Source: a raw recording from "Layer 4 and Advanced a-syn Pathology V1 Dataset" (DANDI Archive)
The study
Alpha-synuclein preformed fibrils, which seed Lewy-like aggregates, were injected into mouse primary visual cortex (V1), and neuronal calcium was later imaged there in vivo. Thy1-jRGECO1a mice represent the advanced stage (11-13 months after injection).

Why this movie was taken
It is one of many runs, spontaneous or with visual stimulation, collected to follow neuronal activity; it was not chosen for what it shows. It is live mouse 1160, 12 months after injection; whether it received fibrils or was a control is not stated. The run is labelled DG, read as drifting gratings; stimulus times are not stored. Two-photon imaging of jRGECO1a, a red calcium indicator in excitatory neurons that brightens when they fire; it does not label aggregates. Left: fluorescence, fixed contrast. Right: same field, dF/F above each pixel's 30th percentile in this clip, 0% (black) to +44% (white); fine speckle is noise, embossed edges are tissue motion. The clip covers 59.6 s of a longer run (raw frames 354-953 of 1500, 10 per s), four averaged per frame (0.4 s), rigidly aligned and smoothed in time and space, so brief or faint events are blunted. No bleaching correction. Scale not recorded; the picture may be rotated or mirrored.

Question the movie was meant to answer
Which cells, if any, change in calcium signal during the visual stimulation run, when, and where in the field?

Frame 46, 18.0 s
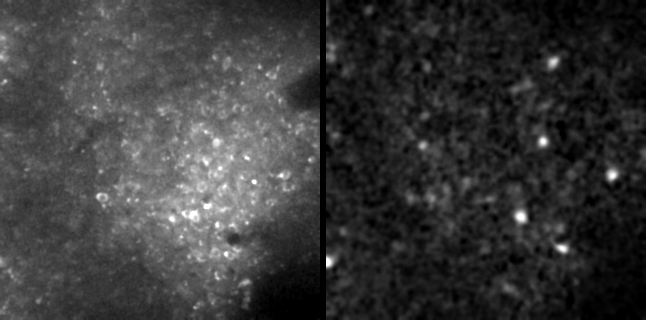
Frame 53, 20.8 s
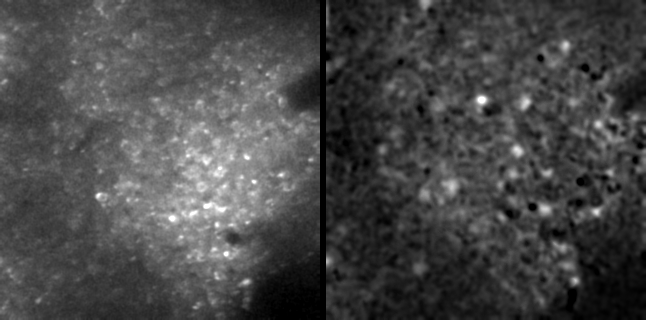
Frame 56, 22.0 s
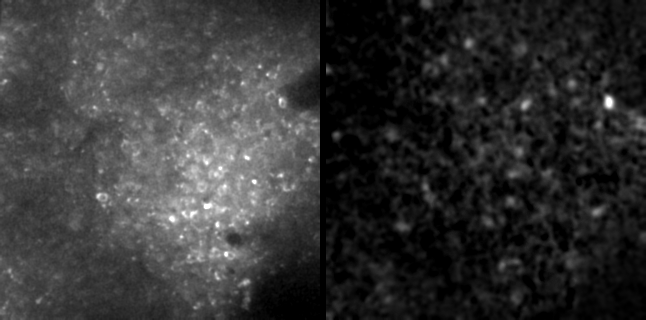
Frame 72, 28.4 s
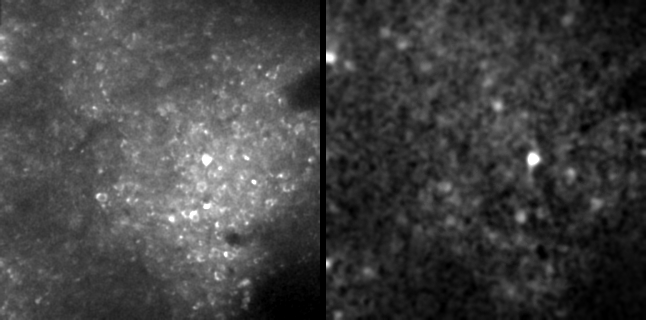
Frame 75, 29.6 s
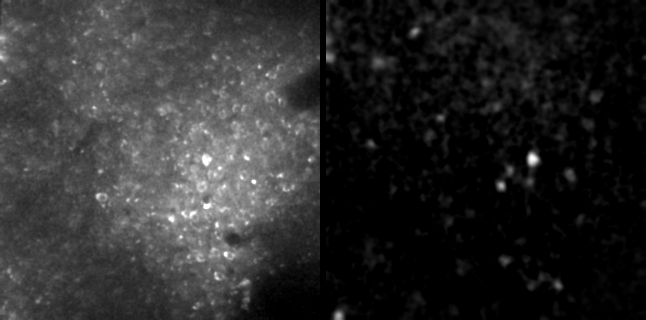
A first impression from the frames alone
A specific set of neurons fires together twice, about 33 s apart, both times as the neuropil falls quiet. The same separated somata light together at 17.6-18.0 s and 50.4-50.8 s, with a partial, staggered version (upper-middle, right-hand, dominant lower and upper cells) at about 40.4-42.0 s. The notes report the recurrence. What they do not develop is its timing against the haze. At 18.4 s the haze collapses just after the group fires, at 50.8 s the field is already below reference, and at 42.4 s the right-hand cell outlasts the dip. A set that fires on the falling phase of shared neuropil activity could be late or offset-responsive, tied to one grating condition, or an internally generated assembly. The 33 s gap would suit a repeating stimulus list with roughly 4 s steps, but that is a guess, and the partial return at 41 s does not fit one response per list.

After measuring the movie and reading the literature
Cell group refires; link to quiet background fails
Some neurons that fire together at 18 seconds fire together again about 23 and 33 seconds later, but not because the background goes quiet; the field as a whole follows a hidden 4-second rhythm seen only in grating runs, although only one of six of these cells clearly follows that rhythm itself, so what drives the group is undecided.

Two tests decide this finding, and one cannot be run. The claimed tie to falling neuropil came out against the reader. The claim that gratings drive this group needs a stimulus log, which is not stored, and the substitute I ran gave it little support.

What is seen: scattered V1 excitatory neurons brighten together at 17.6-18.0 s, and several brighten again near 41 s and at 50.4-50.8 s. Of ten cells selected from the first event alone, seven are active at 41 s and five at 50 s, against 14 and 13 of 82 other cells. Random sets of cells rarely match this (p<0.0002 and 0.003-0.006). But the group does not fire 'twice': four other epochs, including 1.6 s and 10.4-11.6 s, pass the same threshold. Across the whole population, 40.8 s matches best (r=0.48, p=0.03) and 50.8 s is within chance (r=0.27). The bright lower cell is absent at 50 s.

The neuropil link fails. Group cells peak on falling neuropil 39% of the time, against 36% of frames. Only three of eleven collapses follow group firing.

Across cells, activity in all four grating runs (three mice) repeats with a 4.0 s period, and in neither of two spontaneous runs. Here 18 of 92 cells have their best period there, against 8 of 106 and 8 of 103 in the spontaneous runs. I infer a hidden stimulus cycle of about 4 s (95%). It also paces the haze, which would make firing near a fall common.

Whether the group follows that cycle is untested in the proper sense. Only one of its six cells shows the 4 s rhythm, and the six-cell mean does not. Returns to 41 s miss a whole number of cycles by 0.1-1.1 s, and returns to 50 s by 0.5-1.7 s. Shared visual drive is still the simplest account (about 50%), with internal or state-driven coactivity (25%) and overlap of often-active cells (20%) open.

Averaging and smoothing could make staggered firing look simultaneous, and the display baseline exaggerates the dips. Neither creates a return 23-33 s later, and motion is small at these frames. The clip is an excerpt, and the same cells are not identifiable in other movies. Injection status is unknown, so nothing bears on synuclein.

No source paper was found. The nearest opened paper, PMC8376248, already describes recurring V1 ensembles in evoked and spontaneous activity. Nothing biological is left as new; the practical by-product is that the stimulus period can be recovered from unlabelled recordings.

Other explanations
1) Internally generated or state-driven assembly, about 0.25. FOR: five of six cells show no 4 s comb and both returns are off the exact cycle; more group cells than chance take part at 41 and 50 s; non-chance pattern repeats occur without gratings in spontaneous run 672 (1.6% of far frame pairs r>0.4 vs 0.04% null). AGAINST: not in the same mouse's spontaneous run 474 (0.02% vs 0.02%); the field is paced by a 4 s cycle.
2) Chance overlap of frequently active, selected cells, about 0.2. FOR: whole-population match at 50.8 s inside the null; only 5 of 10 cells return; four separate epochs pass the same threshold. AGAINST: 7 of 10 at 41 s, p<0.0002 versus random cells.
3) Firing specific to falling neuropil, about 0.03: 39% vs 36%, 8 of 11 collapses without the group. A true grating-offset response cannot be tested without stimulus times.
4) Motion, focus, monitor light, below 0.03: registration normal at these frames; dark-area modulation does not show the equal additive slope of a light leak (corner 0.02, vessel 0.16 per unit of bright area). Against this dismissal: motion has 4 s power in 471 (4.8x median) and 572 (1.8x), though not here (1.07x) or in 604 (0.41x).
5) Processing: four-frame averaging and 1-2-1 smoothing can make cells staggered by up to about 1 s look simultaneous, and showing 59.6 s of the run hides other occurrences. They cannot create a return 23-33 s later, and spatial smoothing (2 px) cannot link cells tens of pixels apart. The fixed 30th-percentile baseline makes the haze go black in dips, exaggerating the 'collapse'. Spontaneous movies, processed alike, lack the 4 s comb.

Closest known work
Nearest: PMC8376248 (opened, passages): recurring V1 layer 2/3 ensembles in spontaneous and grating-evoked activity with shuffle controls. Same kind of recurrence; differs in GCaMP6, many trials, known stimulus times, no fibrils. PMC11015011 (opened, passages): V1 ensembles repeatedly coactivated by drifting gratings, orientation-selective; same kind as the preferred explanation. PMC6181368 (opened, passages): Thy1-jRGECO1a V1 cells respond to eight-direction gratings; no group recurrence in the passages read. PMC8643497 (opened, passages): intrastriatal fibril seeding, somatosensory cortex, raised whisking-associated correlation; different area and indicator. PMC8397766 (abstract only): stable V1 grating responses. Left as new: nothing in biology; only that the stimulus period can be read back from these unlabelled recordings.

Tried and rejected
First region detection was swamped by motion edges; replaced in a check. The similarity-by-lag profile lay inside the circular-shift null, but that null keeps each cell's own rhythm and cannot reveal a stimulus cycle. Neuropil phase at 4.0 s is stable to about 0.4-0.5 s between halves within each measure (the two measures used opposite sign conventions and were not compared). Group mean against shifts by multiples of 4 s, p=0.04, is carried by 11 s activity, not by 41 or 50 s. List length (16 or 32 s) not pursued: lag peaks stand out only in this movie. My first draft said the group was locked to the gratings with 0.7 probability; the per-cell comb did not support that and it was lowered to 0.5.

